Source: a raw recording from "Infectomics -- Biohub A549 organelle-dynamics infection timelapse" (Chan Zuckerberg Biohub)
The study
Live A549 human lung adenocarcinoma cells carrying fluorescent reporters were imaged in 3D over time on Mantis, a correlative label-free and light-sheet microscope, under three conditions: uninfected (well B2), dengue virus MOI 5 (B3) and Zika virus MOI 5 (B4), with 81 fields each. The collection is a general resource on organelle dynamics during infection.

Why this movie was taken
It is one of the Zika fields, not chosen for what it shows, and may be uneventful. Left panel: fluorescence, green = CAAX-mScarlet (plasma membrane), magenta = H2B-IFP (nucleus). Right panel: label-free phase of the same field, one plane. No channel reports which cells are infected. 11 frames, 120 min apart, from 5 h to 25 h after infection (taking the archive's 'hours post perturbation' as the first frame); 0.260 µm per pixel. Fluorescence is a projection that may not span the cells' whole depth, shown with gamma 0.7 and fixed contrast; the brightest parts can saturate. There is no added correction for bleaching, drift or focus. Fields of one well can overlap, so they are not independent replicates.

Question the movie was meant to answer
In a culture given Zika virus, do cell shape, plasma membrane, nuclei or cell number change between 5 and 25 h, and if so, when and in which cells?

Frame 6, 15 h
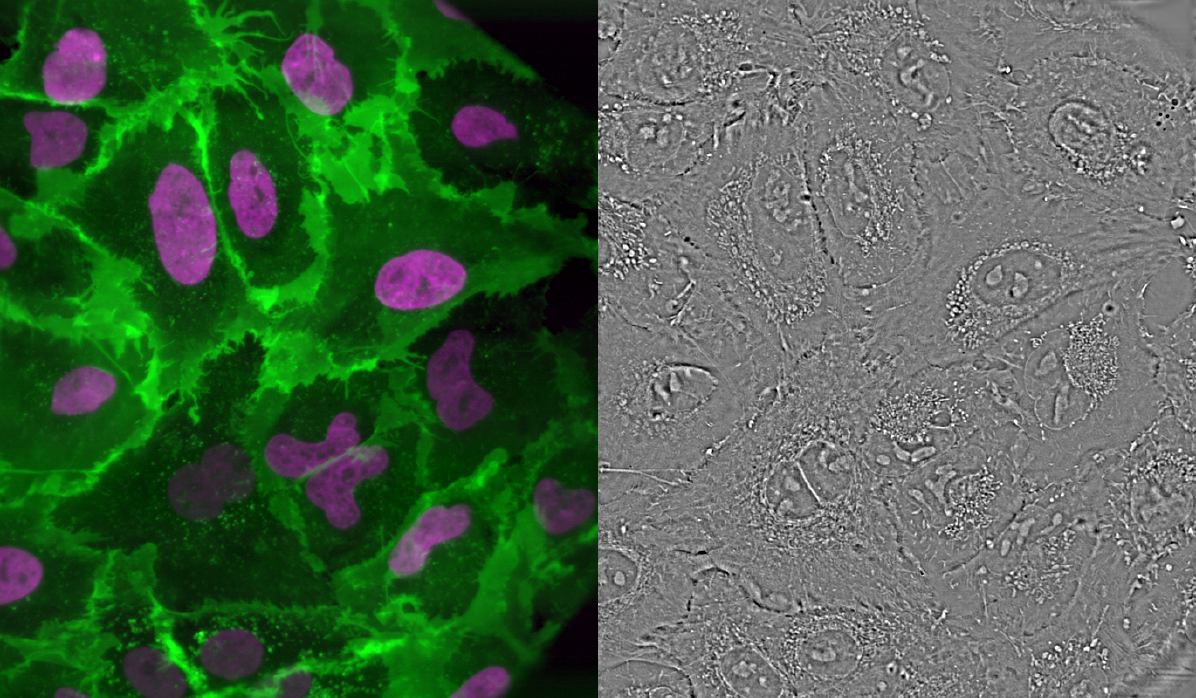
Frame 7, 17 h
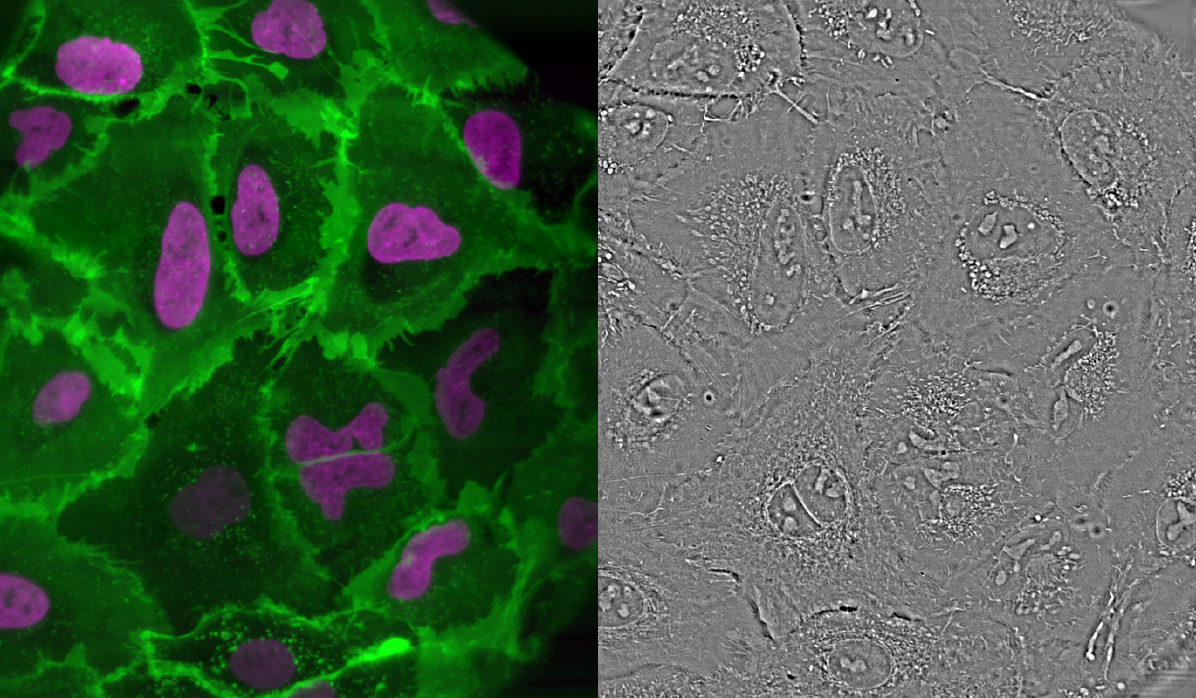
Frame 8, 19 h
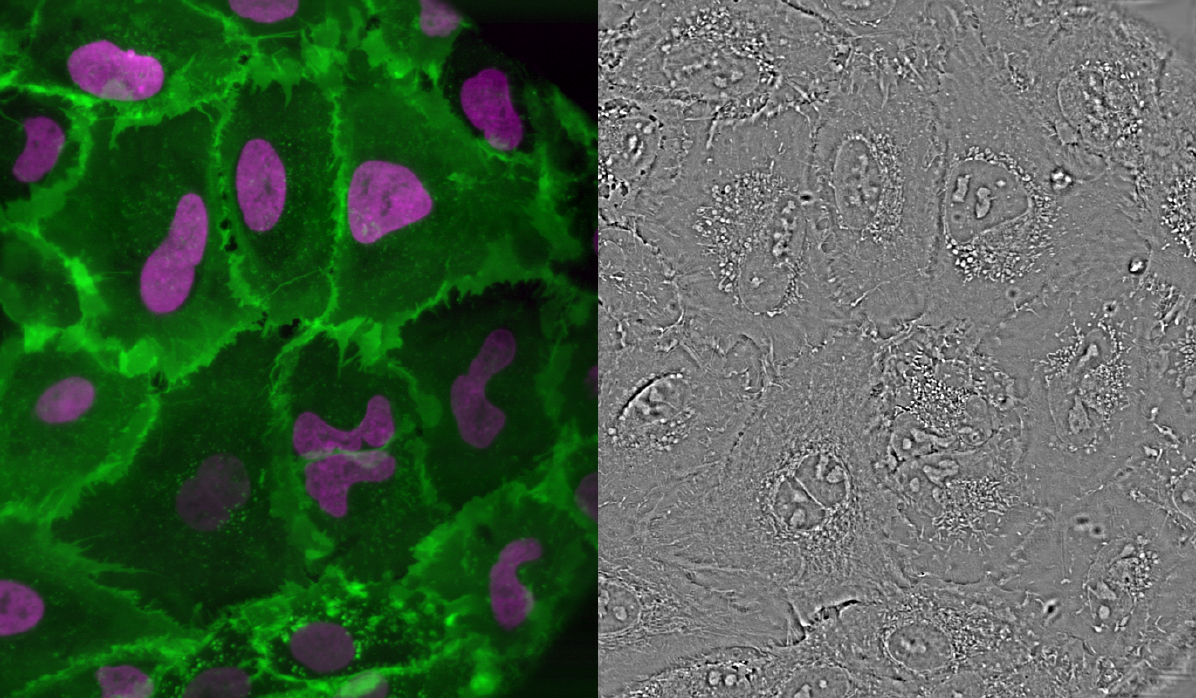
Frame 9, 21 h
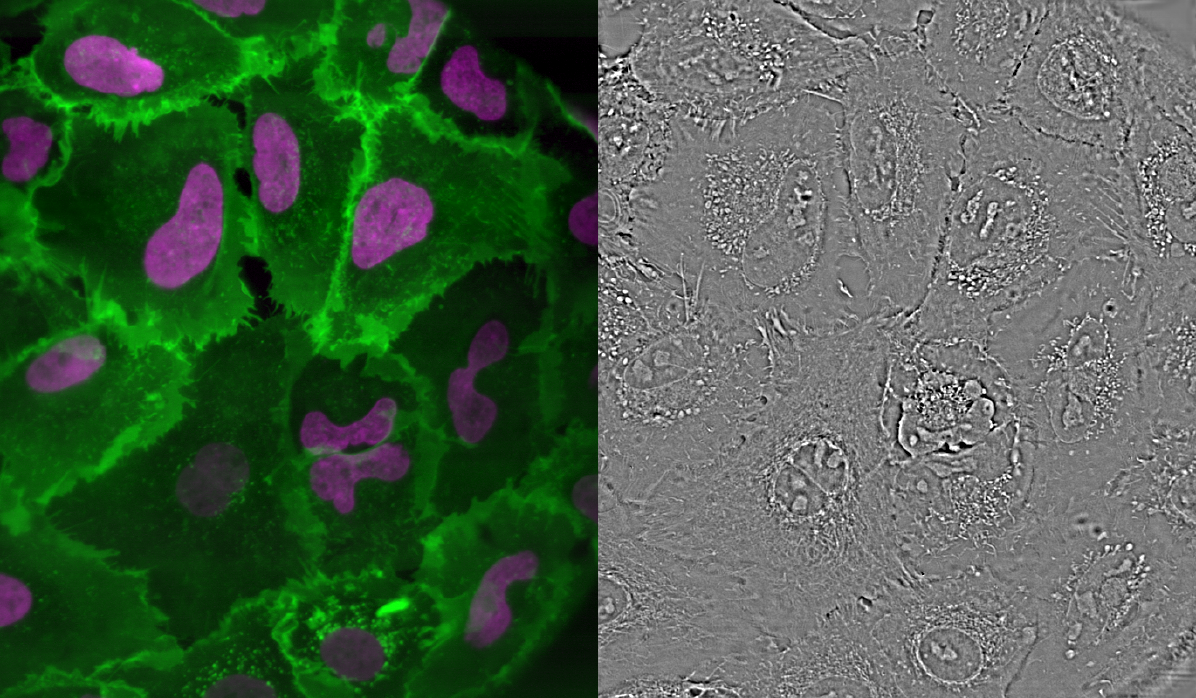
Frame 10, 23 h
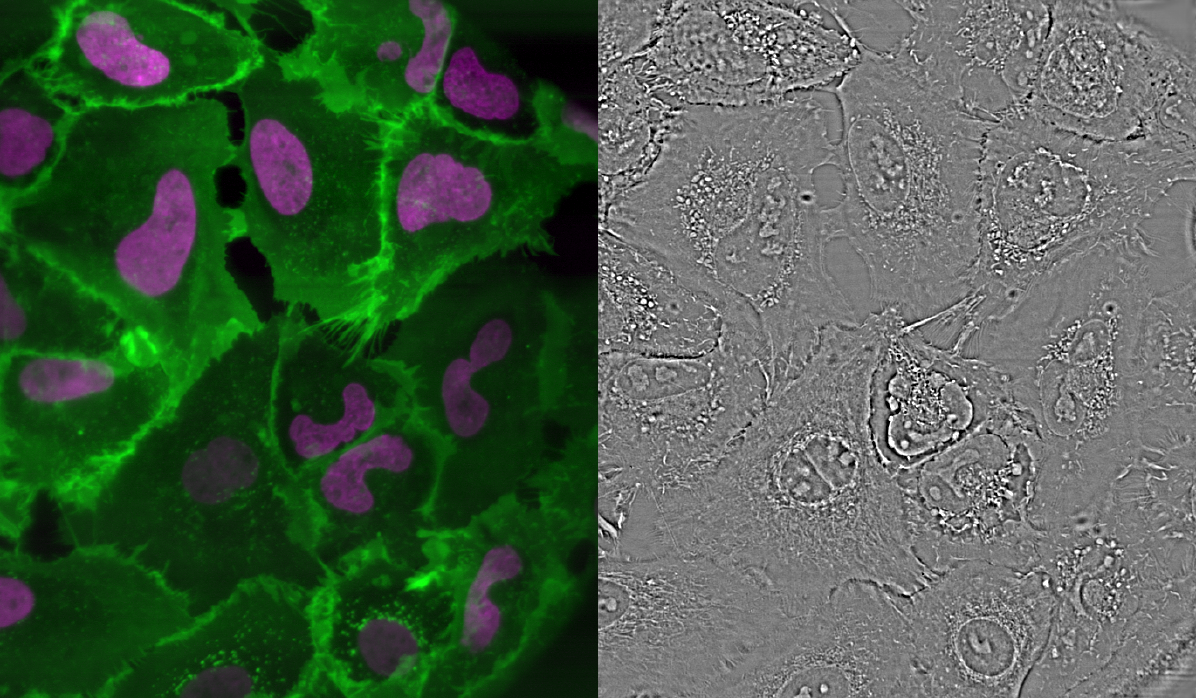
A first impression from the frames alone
Nuclei bend progressively and persistently around a clear, organelle-associated hollow. Seen: the nucleus right of the daughters is already bent at 15 h, narrows into a crescent and keeps deepening its notch to 25 h (about 32 to 75 µm² in the earlier measurement). A smoother zone sits in the hollow, with granules around it. The lower-right nucleus also ends as a C. Known: Zika can build a replication compartment around the centrosome and make the adjoining nucleus bean-shaped. Inference: a compartment growing at the centrosome would explain the one-way change, but ordinary organelle crowding or squeezing could too. The uninfected fields checked earlier stayed mostly convex, which is suggestive but comes from one well per condition.

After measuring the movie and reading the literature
Nuclei bend in one Zika-exposed field
In one of three fields from a Zika-exposed lung-cell culture, 5 of 11 measurable nuclei were deeply notched at 23 hours, each curving around the cell's own organelles; this looks like the bean-shaped nuclei already described beside Zika's replication compartment, but the two other Zika fields did not show deep lasting notches and nobody tested whether these cells were infected.

The evidence against comes first. Nothing in this movie shows which cells are infected, and deep, lasting notches did not recur in the two other Zika fields opened (0 of 21 and 0 of 26 tracks). Milder notches were as common in uninfected fields (5 of 66 tracks) as in those two Zika fields (5 of 47). The dengue field could not be opened.

What is seen is nonetheless real. At 23 h, 5 of 11 measurable nuclei in this field are deeply notched. The cell to the right of the daughters goes from 32 µm² at 15 h to 74 at 25 h, and the lower-right cell from 7 µm² at 13 h to 52 at 25 h. Single-plane phase shows the same outlines, so projection did not create the shape, though it can hide lobes out of plane and so alter the measured depth. The two-hour interval hides the division and any quick relaxation. This field was also picked out by the first reader for its bent nuclei, which exaggerates its contrast with others.

The description needs changing. The first cell was deep by 11 h, shallowest at 15 h and no deeper after 17 h; the lower-right cell's depth falls slightly at 25 h. The probable mother was notched at 9 h and both daughters were deep by 15 h. The hollow begins granule-filled in the first cell, and a smoother disc appears only later; its texture mostly overlaps that beside ordinary nuclei.

Among explanations, a compartment growing beside the nucleus fits best, at a little under even odds. In SNB19 cells, Zika's viroplasm forms around the centrosome and the neighbouring nucleus typically turns bean-shaped, with mature bodies rising from 23 % to 79 % of infected cells between 12 and 24 h. Live imaging elsewhere shows such compartments converging beside the nucleus. Timing and geometry agree; cause is inferred. At 23-25 h, 0 of 102 uninfected nucleus-frames passed the same depth against 9 of 22 here, one of them a dying nucleus, but this is one well per condition and the family is not three independent cells.

Ordinary organelle crowding or a local field effect is nearly as likely, and stress is possible because one bent daughter dies by 25 h. The archive has no paper. What is left as new is small: a live time course in A549 of a nuclear shape already described. Staining for double-stranded RNA, ER and pericentrin, with blind scoring of all fields, is the missing test.

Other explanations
1. Ordinary organelle crowding or a field/lineage effect, independent of virus (0.35). For: mild kidney nuclei in uninfected 6_001; mild-notch rates alike in other Zika and uninfected fields; hollow often granular; one well per condition; mother and two daughters are not independent. Against: no single uninfected nucleus held a deep notch. 
2. Stress or early death (0.13). For: one bent daughter fragments by 25 h and its sister turns refractile from 21 h. Against: A and B stay flat and intact. 
3. Squeezing by neighbours (0.04). Against: A and B are spread and their hollows face their own cytoplasm. It is possible for the daughters, pressed together at a shared membrane. 
4. Projection, segmentation or bleaching artefact (0.03 for A and B). Against: single-plane phase shows the same nuclear outlines, and the cut-off sweep holds apart from one value.

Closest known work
PMC8699624 (opened at searched passages), the nearest: in SNB19 astrocytoma cells Zika forms a toroidal, centrosome-organised viroplasm and the adjacent nucleus is typically distorted into a concave bean shape. Same: virus, hours, nuclear shape. Differs: stained cells identify the compartment; another cell line; no nuclear-shape time course in the passages read. Left as new: only a per-nucleus live time course in A549, without proof of infection. 
PMC10754076 (opened at searched passages): live imaging of Zika compartments growing, merging and converging beside the nucleus. Differs: compartment labelled; no passage on nuclear deformation came up. 
PMC13517270 (opened at searched passages): NS3 alone makes a similar body; toroid is strain-dependent. Differs: no nuclear-shape result found by the search terms. 
PMC12968617 (abstract only): vimentin cage in dengue and Zika infection.

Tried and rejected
Whole-field solidity counts: uninfected flags were mostly merged pairs, mitoses and blebs, so I inspected galleries, split merges and then tracked nuclei. Solidity below 0.9 still gives 2 of 102 uninfected nucleus-frames at 23-25 h, and depth above 2.6 µm gives 1 of 136 at 17-21 h. The claim of a weak repeat in 3_002 was dropped for deep notches after tracking. The claim that the clear hollow is unusual was dropped. Not runnable here: infection or centrosome staining, dengue comparison, blind scoring of all 81 fields per well. No p-value is given because frames repeat the same nuclei and fields may overlap.

